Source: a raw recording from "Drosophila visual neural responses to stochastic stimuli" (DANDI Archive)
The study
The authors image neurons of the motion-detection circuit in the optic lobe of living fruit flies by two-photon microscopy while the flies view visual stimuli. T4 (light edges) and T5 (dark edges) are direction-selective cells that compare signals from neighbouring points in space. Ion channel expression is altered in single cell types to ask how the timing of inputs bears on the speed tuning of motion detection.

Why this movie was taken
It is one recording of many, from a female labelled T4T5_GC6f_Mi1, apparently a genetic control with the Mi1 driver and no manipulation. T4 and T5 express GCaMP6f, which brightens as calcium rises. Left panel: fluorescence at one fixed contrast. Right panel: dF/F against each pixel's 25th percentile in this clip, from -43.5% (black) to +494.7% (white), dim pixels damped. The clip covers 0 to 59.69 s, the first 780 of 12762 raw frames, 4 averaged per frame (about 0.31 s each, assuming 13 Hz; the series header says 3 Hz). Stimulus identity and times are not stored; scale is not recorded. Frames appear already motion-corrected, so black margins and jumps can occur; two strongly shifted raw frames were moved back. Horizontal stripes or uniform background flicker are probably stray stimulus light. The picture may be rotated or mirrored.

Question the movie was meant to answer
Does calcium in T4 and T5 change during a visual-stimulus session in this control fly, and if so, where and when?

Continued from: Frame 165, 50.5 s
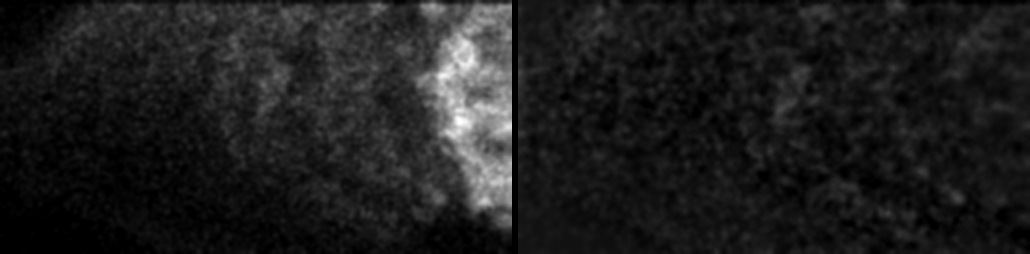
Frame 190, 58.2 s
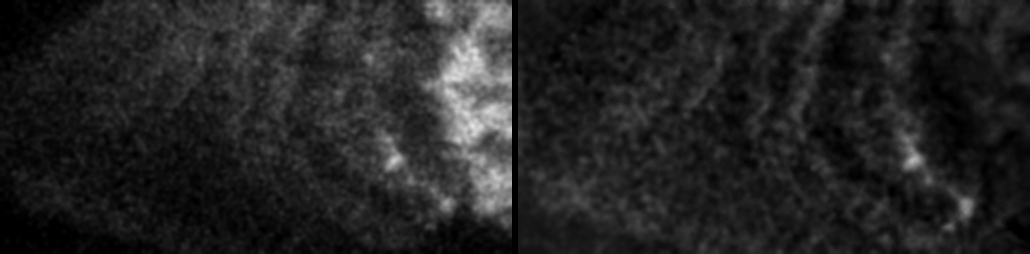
The T4/T5 processes of the curved strip that was active from 27 to 32 s are active again, and again for about 5 s. The strip rises at 51.1 to 51.4 s, is strongest at 52.3 s with its main clump in the same lower part as before, is still bright at 54.8 s and declines through 56.6 s, in raw fluorescence too. The bright tissue shifts only modestly, and the strip holds its place once this is removed, so calcium entry is likely. As before, the rest of the neuropil is quiet and the background light is low, so these cells are probably driven, or released from inhibition, during a dark phase of the display. This outlasts a brief GCaMP6f transient, suggesting continued or repeated input.

From 56.9 s the background and the whole neuropil brighten, signal appears near the lower margin close to the bright tissue, and a separate set brightens at the upper far side. By 57.5 s a strip next to the bright tissue is bright and still is at 58.2 s. It is the strip that flashed at 9 and 33 s, not the sustained one. Parallel bands appear with it; they may carry weak calcium in several layers, or a focus shift, since the bright tissue changes texture.

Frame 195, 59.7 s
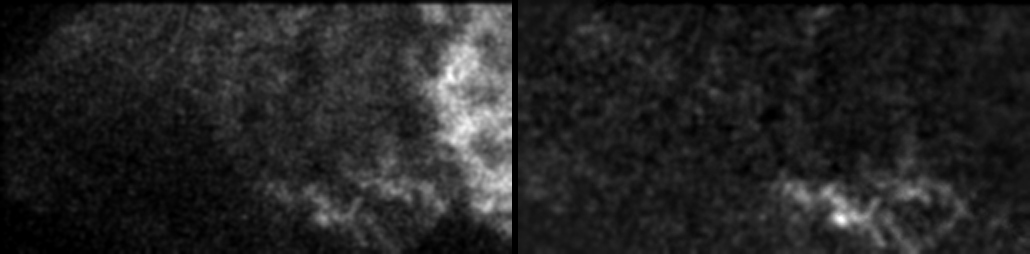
T4/T5 processes end the clip with activity spreading along the lower neuropil, away from the bright tissue. The upper clump of the strip next to the bright tissue outlasts the parallel bands at 58.5 s and fades by 59.1 s, supporting calcium there. Its response is brief, as at 9 s. The strip's lower clump dims, then flares at 59.1 s as weaker spots appear near the lower margin. By 59.4 s those spots have become a strong patch, and by 59.7 s the signal reaches farther into the middle neuropil as a branching network, in raw fluorescence too, perhaps dendrites or terminals.

The bright tissue moves far less than this spread, so successive calcium entry is likely, possibly from an edge crossing neighbouring retinotopic positions. The path and pace match the start of the sequence at 11.1 to 11.7 s almost exactly, about 48 s earlier, and again follow a flash of the strip next to the bright tissue. The same cells are therefore probably being driven by a repeat of the same stimulus. The sequences at 34 and 46 s ran the other way in a separate, parallel band, which fits layers with opposite preferred directions. Layer number, T4 versus T5 and the stimulus itself are not recorded here.

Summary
T4 and T5 compare light signals from neighbouring points in space, and preferred-direction motion depolarises them. Calcium enters and GCaMP6f brightens. Here the cells stay near rest until 8 s, then respond in a repeating programme. When the background first brightens, a strip next to the bright tissue flashes (9 to 10 s), and activity then sweeps from the lower margin into the middle neuropil (11.1 to 12.9 s). Small patches follow (13 to 23 s), and the same sweep repeats (23.4 to 24.9 s). A second strip then holds raised calcium from 26.8 to about 32 s, through several brain shifts. From 32.4 s the widest burst begins: the first strip flashes again and activity runs along another band, in the opposite direction (33.8 to 35.1 s). After quiet from about 38.8 to 44 s, that reverse sweep repeats (45.5 to 47 s). The sustained strip returns (51.1 to 56.6 s), then the first strip, and at 59.1 to 59.7 s the first sweep starts again. Such ordered recruitment suits retinotopic cells driven by edges moving in alternating directions.

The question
Yes. Calcium very probably changes in T4/T5 processes, in restricted groups within curved parallel bands. The clearest evidence is the strip that moves with the brain yet stays bright (28.0 to 30.5 s) and the sweeps that travel much farther than the tissue shifts (11.1 to 12.9, 23.4 to 24.9, 33.8 to 35.1 and 45.5 to 47 s). The responses are very probably tied to the stimulus. They recur at about 12, 24 and 48 s intervals, and background light outside the tissue rises near 8 and 32 s, falls around 22 to 26 and 46 to 50 s, and rises again near 57 s. In two other control flies the background rises and falls at nearly the same times, so a shared stimulus programme is likely. The bright tissue shows no localised response, only slow drift and a diffuse rise of about 14% at 32 to 34.5 s that coincides with movement. Rims are movement. The stimulus itself, T4 versus T5 and layer number are not recorded; all times assume the 13 Hz rate.

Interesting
1. The two directions of travel use different bands. With brain shifts removed, the 12 and 24 s sweeps share one band, the 34 and 46 s sweeps share another, and the two strips make a third and fourth, roughly a tenth of the field's width apart. In other work T4/T5 axons end in four lobula plate layers, one for each cardinal direction (PMC5582866), so this neuropil is probably lobula plate. I am confident of the separate bands, moderately of the layers. Edges in four directions with a layer marker would test it.

2. Each sweep occurs twice in the same direction, once around a rise in background light and once during a fall. A light edge followed by a dark edge would do this, with T4 and then T5 cells of one preferred direction sharing a layer. Confidence is moderate to low. Subtype-specific drivers and the stimulus record would settle it.

3. One strip stays active for about 5 s in each of the two dark phases that follow a falling background, but not in the dark opening of the clip. Its cells may receive lasting input after a dark edge, or be released from inhibition. I am sure of the repeat and duration, not the cause. Longer dark periods and voltage imaging would separate these.

